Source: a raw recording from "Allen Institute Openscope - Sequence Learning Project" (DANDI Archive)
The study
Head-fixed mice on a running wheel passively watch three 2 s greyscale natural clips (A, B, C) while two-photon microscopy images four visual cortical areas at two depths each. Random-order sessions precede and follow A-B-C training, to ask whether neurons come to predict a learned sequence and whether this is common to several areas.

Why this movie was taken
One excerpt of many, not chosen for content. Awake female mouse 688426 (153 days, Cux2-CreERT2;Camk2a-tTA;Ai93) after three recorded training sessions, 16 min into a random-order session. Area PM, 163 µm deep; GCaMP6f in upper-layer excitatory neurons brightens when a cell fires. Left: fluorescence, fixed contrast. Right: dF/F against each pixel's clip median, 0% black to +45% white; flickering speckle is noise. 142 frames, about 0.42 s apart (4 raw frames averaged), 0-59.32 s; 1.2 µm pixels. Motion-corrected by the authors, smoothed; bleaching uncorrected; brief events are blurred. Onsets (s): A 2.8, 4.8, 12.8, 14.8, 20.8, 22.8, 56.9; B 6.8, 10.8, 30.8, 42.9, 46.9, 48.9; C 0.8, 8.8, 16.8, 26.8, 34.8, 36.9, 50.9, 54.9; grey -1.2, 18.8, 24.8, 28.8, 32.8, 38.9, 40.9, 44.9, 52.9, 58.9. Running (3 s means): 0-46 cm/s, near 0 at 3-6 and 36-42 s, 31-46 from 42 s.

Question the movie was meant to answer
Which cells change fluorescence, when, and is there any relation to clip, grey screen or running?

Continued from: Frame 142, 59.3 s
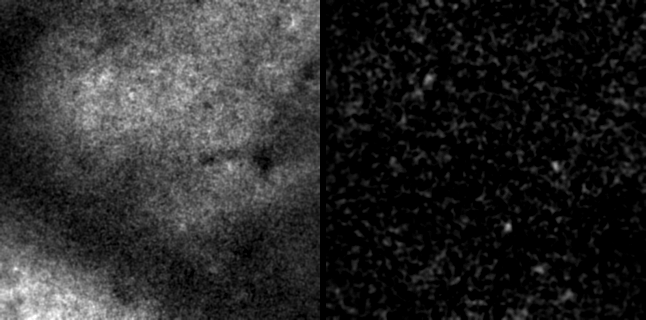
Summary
Layer 2/3 excitatory neurons in PM combine visual, recurrent, feedback and arousal-related inputs. When one spikes, calcium entry brightens GCaMP6f in its soma, and clearance dims it. Firing was sparse, but the same cells returned again and again, in groups with a fixed order and locked to the 2 s presentations.

One group ran as a sequence of about 1.5 s: central and edge cells, then a mid-field soma, then cells across the field and in the shaded tissue. The mid-field soma peaked at 10.5, 12.6, 24.4, 32.4, 50.5 and 58.5 s, and parts of the sequence ran at 0.0, 6.3 and 40.0 s. A second group, a ring-shaped soma with a partner in the shaded tissue, fired at 26.5–26.9, 28.6, 44.6 and 46.7 s; the ring soma alone stood out at 2.5, 36.6 and 38.7 s. A third, a soma beside a small edge vessel with a corner source, fired at 4.2, 30.3, 34.1–34.5 and 54.3 s; after the last three, a central soma followed within about a second. Other cells fired once or twice, including a scattered set at 41.7–42.5 s. Apparent changes in vessel sharpness were no larger than frame noise, so focus shifts are not needed to explain these events.

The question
The movie shows clearly which cells change and when, and that they follow the presentations: of all repeat periods tested from 1.2 to 4 s, only 2.0 s stands out. The listed clip names do not predict which group fires. They do if each stimulus was on the screen about 22 s, or 11 presentations, later than listed. From 20.8 s, where this can be checked, the mid-field soma then fires in four of five full C presentations, the ring soma in all six A and the vessel-side soma in all three B, with almost nothing strong from these three elsewhere.

Two other observations agree. In this mouse's A-B-C training recording a week earlier, sources at the same positions fired in C, A and B respectively, at about the same moments of the clip. An AM recording from this session also fits its list only with a delay of about 22 s, whereas a V1 recording from another mouse fits with none. A timing error in this session's list is therefore likely, though it is inferred, not documented. Grey, once shifted, is followed by no repeated group. No conclusion about running is safe, because its values may carry the same error. One minute cannot test sequence learning.

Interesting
1. Each clip seems to be written as an order of brief bursts in different cells rather than as a steady response. In mouse V1, responses to repeated natural movies are likewise sparse episodes that are stable in time but vary in gain (PMC8397750). I am confident of the order and fairly confident of the clip identities. Realigning the whole session to a photodiode signal would settle both.

2. A central soma fires just after each shifted B ends (31.1, 35.3 and 55.1 s), whether C, A or grey comes next. The mid-field C cell fires strongly only when C really follows. That looks like a late-B or offset response, not a prediction of C. My confidence is moderate to low, from three cases. Comparing B-to-C with B-to-A and B-to-grey transitions before and after training would test it.

3. Response strength varies. At 40.0–40.4 s the C sequence started but its mid-field soma stayed silent, and the ring soma's responses at 36.6 and 38.7 s were briefer than its episode at 44.2–47.1 s. Arousal, adaptation to repeats or chance could do this. My confidence in any one cause is low. With corrected times, modelling clip, repeat, running and pupil size together would separate them.

